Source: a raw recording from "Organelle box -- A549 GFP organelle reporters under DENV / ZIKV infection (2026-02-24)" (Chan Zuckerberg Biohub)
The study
Live A549 human lung adenocarcinoma cells, each well carrying one GFP-tagged organelle marker (MAP4, TOMM70, VPS35, ATG101, RAB11A or PEX3), were imaged in 3D every 6 h on a spinning-disk confocal, either uninfected (two replicate wells) or infected with dengue or Zika virus.

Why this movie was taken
It is one of many fields collected to follow organelles over time under these conditions, not chosen for what it shows. It is a field from dengue well C6 (9 PEX3 fields; 9 Zika and 17 uninfected fields share the marker). Left: GFP-PEX3, marking peroxisomes, an archive maximum projection that may not span the whole cell depth, shown with gamma 0.7 and fixed contrast; the brightest parts can saturate. Right: label-free phase, one plane, reconstructed from brightfield. No channel reports which cells are infected. Four frames, at 0, 6, 12 and 18 h after the first; filming began a few hours after virus addition, exact delay and dose not given. 0.352 µm per pixel. Cells can move, divide or detach unseen between frames. No correction for bleaching, drift or focus was added.

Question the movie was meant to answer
Do the number, brightness or distribution of peroxisomes, or the shape and number of cells, change over 18 h in a dengue-infected well, and does any change differ from uninfected wells?

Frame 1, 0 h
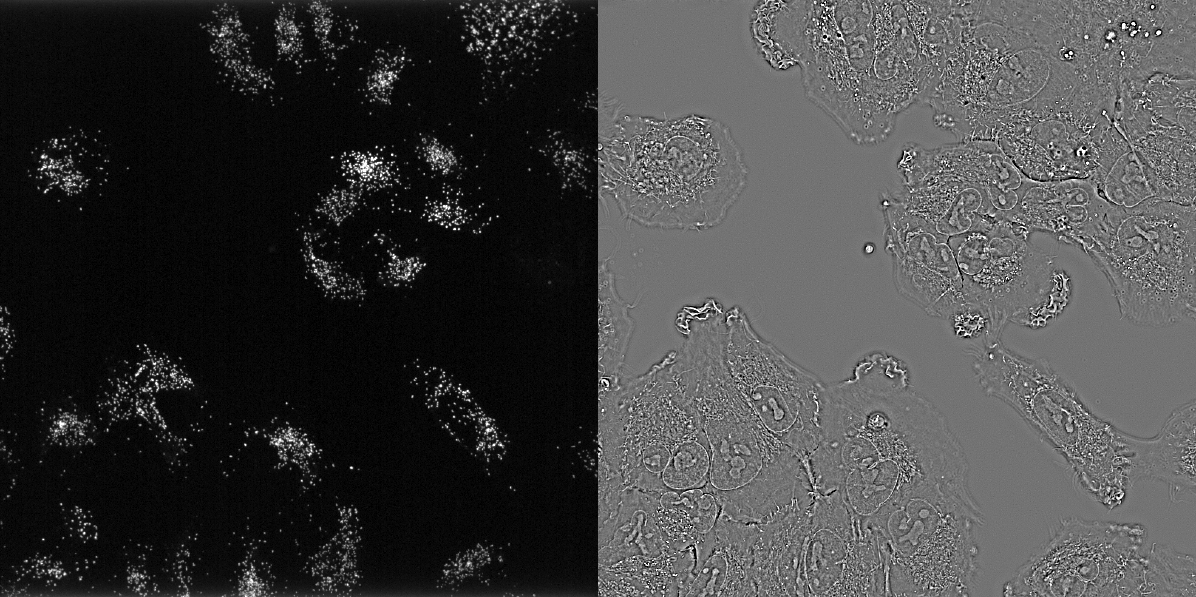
These A549 lung epithelial cells carry GFP on PEX3, a peroxisomal membrane protein that docks PEX19 as it delivers other membrane proteins, so each punctum reports a peroxisome or a tight cluster. Peroxisomes shorten very-long-chain fatty acids, make ether-lipid precursors and break down hydrogen peroxide; they also host MAVS, which helps launch antiviral signalling. Dengue replicates on ER membranes. In other work flavivirus capsid bound PEX19 and peroxisomes became fewer, although Zika capsid reduced them even when it could not bind PEX19 (PMC8874546). The experiment asks whether such a loss, or a redistribution, develops here over 18 h.

At this first time point, a few hours after virus addition, most cells keep abundant, mostly separate peroxisomes, gathered beside the nucleus with a few out in the thin periphery. In the elongated cell they flank the nucleus and crowd toward one end, a layout probably set by microtubules. Brightness and density differ between neighbours, and one cell at the rim of the upper island, with a normal nucleus and granules, has almost no PEX3 puncta. Reporter expression or cell thickness could explain this range as easily as infection.

The cells look healthy: flat, mostly joined in islands with open space between them, nuclei and nucleoli distinct, and several free edges thrown into ruffles, suggesting active protrusion. Nothing identifies an infected cell, and this is not a pre-infection baseline, so any virus effect must be judged against uninfected wells.

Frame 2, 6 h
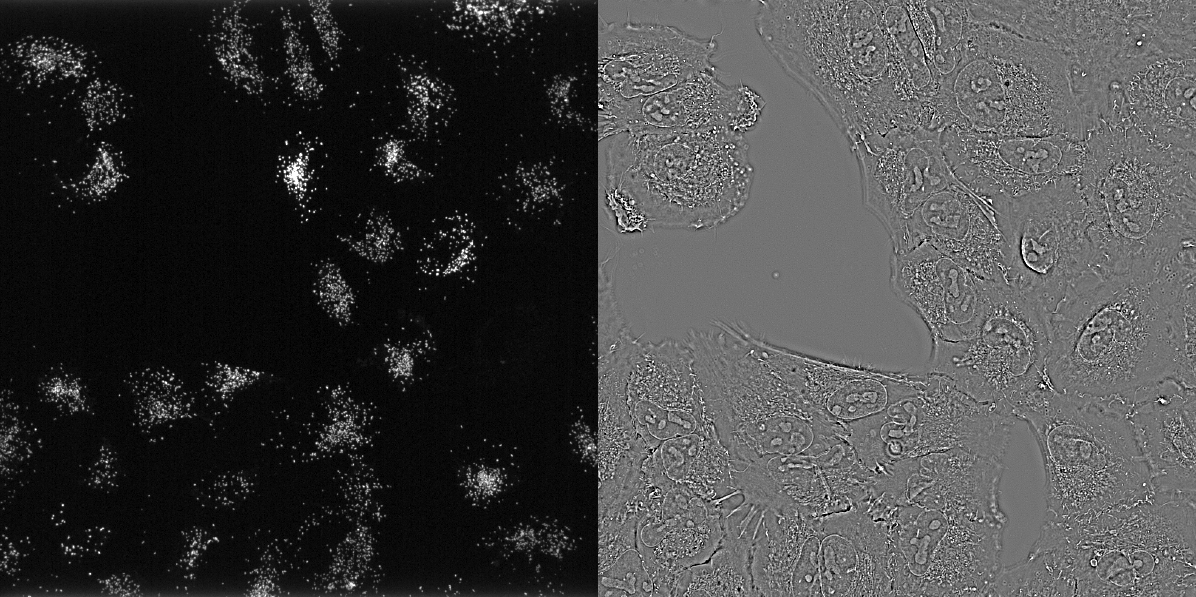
The epithelial cells are spreading and moving together, closing about half of the open space (from roughly a third of the field to a sixth). The upper and lower islands, separate at 0 h, now meet along a continuous front, leaving one large gap and a small slit. Along that large gap, most edges have traded ruffles for smooth, inward-curving outlines, which probably reflect actomyosin tension shared between joined neighbours: in other epithelia, inward-curving edges carry the strongest actomyosin cable and fewer lamellipodia (PMC4510701). The small group across the gap still ruffles. More cells occupy the field, through immigration, division or both, since no mitosis was caught.

Peroxisomes remain abundant and mostly separate in most cells, with no general loss or collapse; detectable puncta rose by about a quarter as cells were added. They still gather beside nuclei, but the layout varies: one cell bordering the gap packs unusually bright peroxisomes between its nucleus and the free edge, while a more compact cell holds them in an arc. Cell shape and polarity could explain both patterns. A large intact cell near the junction of the islands has almost none, probably the unlabelled cell of 0 h. Nuclei and nucleoli stay distinct, so infection, if present, causes no obvious damage yet. Three uninfected fields also lost a third to a half of their open space in these 6 h, so the spreading looks like ordinary growth and migration.

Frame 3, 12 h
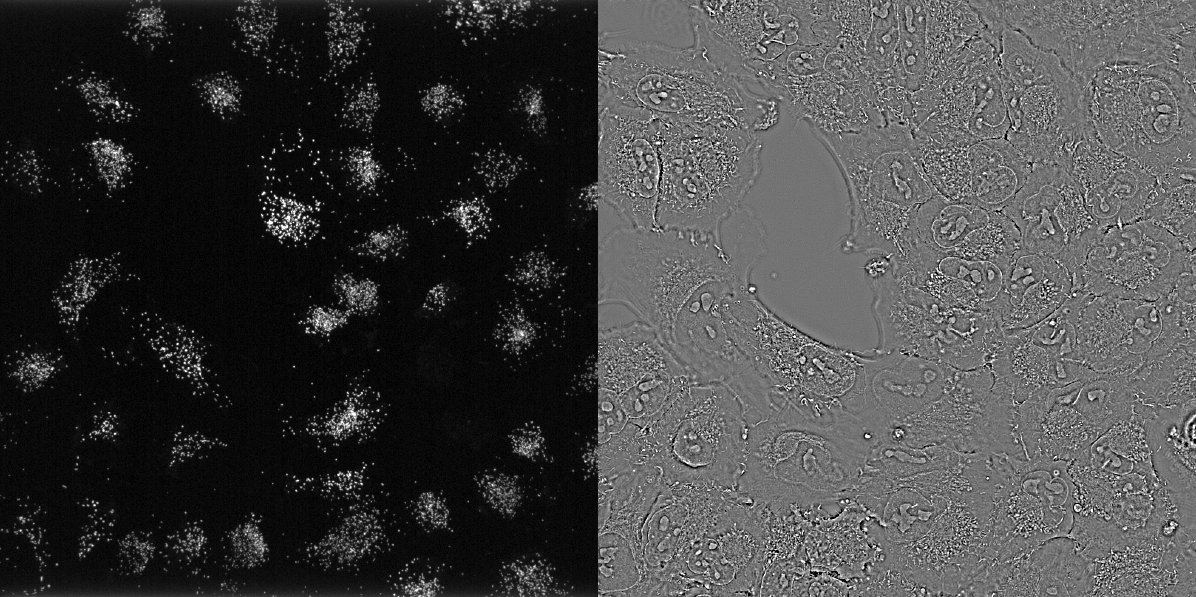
The epithelial cells have advanced into most of the remaining space, approaching a confluent sheet. The small group has joined its neighbours across the upper part of the large gap, the slit has sealed, and thin, nearly granule-free cell margins extend into what is left: the shrunken gap and two small openings at the field edge, together about 7% of the field. The gap's lower border is still a smooth concave arc along one stretched cell, consistent with the tension suggested earlier. More cells are packed into the field; division probably contributes, but six-hour sampling cannot separate it from immigration. One rounded cell at the field edge could be mitotic or dying.

Peroxisomes persist as separate puncta, with no general loss or dimming since 6 h. In the bright gap-bordering cell, probably the same one because its puncta are again more than twice as bright as usual, they have shifted from the free-edge side of the nucleus to beside it and spread apart, with a sparse string outlining the nucleus. Microtubule rearrangement during migration could do this. Two neighbouring cells with intact nuclei now hold only a faint haze instead of puncta; they may be the unlabelled cell of 6 h and a sister, which would fit inherited reporter silence. Many neighbours hold compact clusters, as expected of crowded cells, so nothing here points specifically to dengue.

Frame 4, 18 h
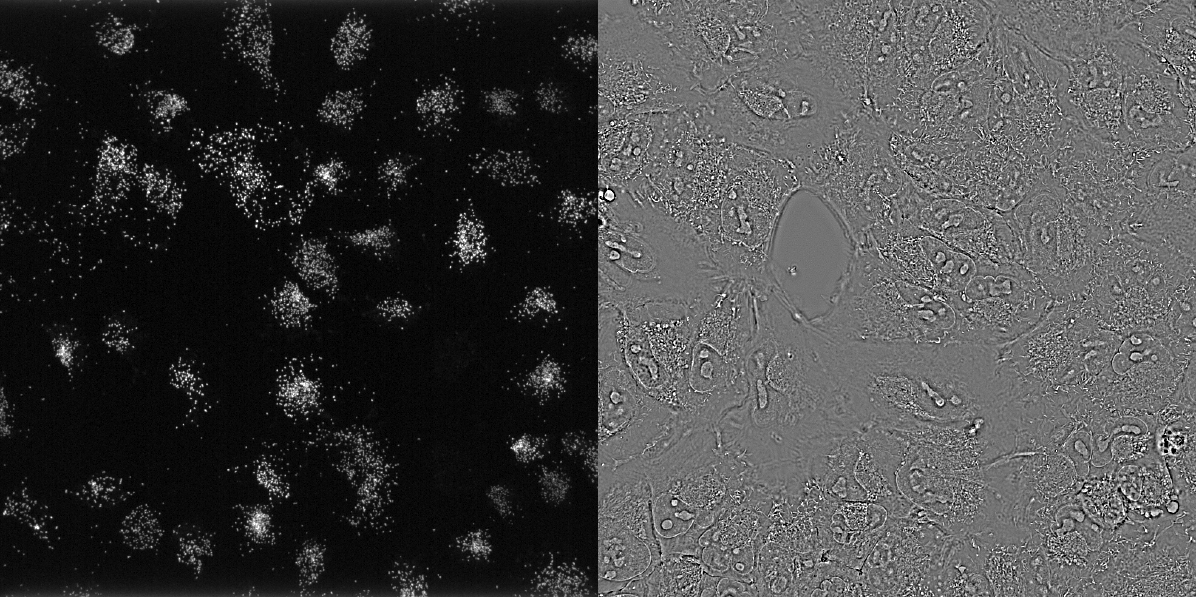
The epithelial cells have nearly sealed the sheet: the large gap has shrunk to a small oval about 40 µm long, roughly 2% of the field, with a smooth, rounded rim. Cells on both sides moved in, and the rounding suggests shared actomyosin tension along the rim, although crawling by the thin cell margins probably contributes.

The bright cell beside the gap, if still the same one, has spread its peroxisomes from a compact cluster into a broad field bending around a nucleus, each punctum about a third dimmer than before. Spreading of the cell, with microtubules carrying the organelles outward and fewer overlapping, could explain this. Other cells keep compact clusters or scatter sparse puncta into broad, thin cytoplasm.

Near the field edge, a rounded, vacuolated cell looks as if it is dying, perhaps the rounded one of 12 h. Close by, two compact, coarsely granular cells lie side by side, and their peroxisomes are the dimmest labelled ones, less than half as bright as usual. They may be stressed, or newly divided daughters still respreading; the dimness may reflect rounding or focus, since paired rounded cells in uninfected wells also have dim puncta. Most other nuclei remain intact and peroxisomes abundant, while the unlabelled cells persist. Over 18 h, this field shows growth and rearrangement without general peroxisome loss: puncta rose about 1.5-fold and their typical brightness fell about 15%, much as in three uninfected fields. Infected-cell-specific effects would still need an infection marker.

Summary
Peroxisomes metabolise lipids, break down hydrogen peroxide and host MAVS, an antiviral signalling adaptor; their layout depends largely on microtubules and cell shape. At 0 h, the A549 cells form separate islands with ruffling free edges, and most gather many distinct PEX3 puncta near the nucleus. By 6 h the islands have met, and most cells along the large gap show smooth, concave edges, suggesting actomyosin tension while the sheet advances. By 12 h the small group has joined the sheet and cells are more crowded; by 18 h only a small oval gap remains. Open space falls from about 33% of the field to 17, 7 and 2%. Division, immigration or both added cells; none was caught dividing. Peroxisomes stay abundant and mostly separate, but their arrangement varies: many crowded cells hold compact clusters, while spread cells scatter theirs. A probable single bright cell beside the gap rearranges its peroxisomes from 6 to 12 to 18 h. A few intact cells show almost no puncta, from 0 h onward. Most cells look intact, although a vacuolated cell and two coarsely granular ones near the edge look abnormal late on.

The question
The movie answers this partly. Cells clearly become more numerous and more tightly joined, from islands at 0 h to a nearly closed sheet at 18 h. Their peroxisomes change distribution as cells spread or crowd, best seen beside the gap at 6, 12 and 18 h. Detectable puncta rise about 1.5-fold, roughly in step with labelled cells, and typical punctum brightness falls about 15%; no general loss or clumping appears. Three uninfected fields behave much the same: open space closes to between 0 and 5%, puncta rise 1.4- to 1.9-fold and brightness falls 12 to 15%. So nothing at field level separates this dengue field from uninfected growth. This does not exclude an effect: infected cells are unidentified, clusters overlap, the projection may miss depth, and no pre-infection frame exists. Timing matters too: in Zika-infected fetal astrocytes, lower peroxisome numbers were counted at 48 h (PMC6678468), so 18 h may be early.

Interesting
1. A large cell right of the gap at 6 h has a distinct nucleus and normal granules but almost no PEX3 puncta. A similar cell is already present at 0 h, and two lie side by side at 12 h, with faint traces at 18 h. The reporter is probably silent in this lineage; peroxisome loss is possible but less likely. Staining for PMP70 or catalase, plus dengue NS3 or E protein, would separate these. I am fairly sure of the missing signal, less sure of the lineage or cause.

2. The bright gap-bordering cell moves its peroxisomes from the free-edge side of the nucleus (6 h) to beside it (12 h), then across a broad field (18 h). Migration may reorient its microtubules. Confidence is moderate from 6 to 12 h, where its puncta stay more than twice as bright as usual, and lower at 18 h, when they are dimmer; imaging every few minutes with labelled tubulin, with and without low-dose nocodazole, would test it.

3. Gap edges change from ruffled to smooth, and the last hole rounds up. Tension in a shared actomyosin rim could help crawling close it, as in other epithelia (PMC4510701). Confidence is moderate for tension, low for its contribution; myosin imaging, laser cuts of the rim, and Rac or myosin inhibition would test it.

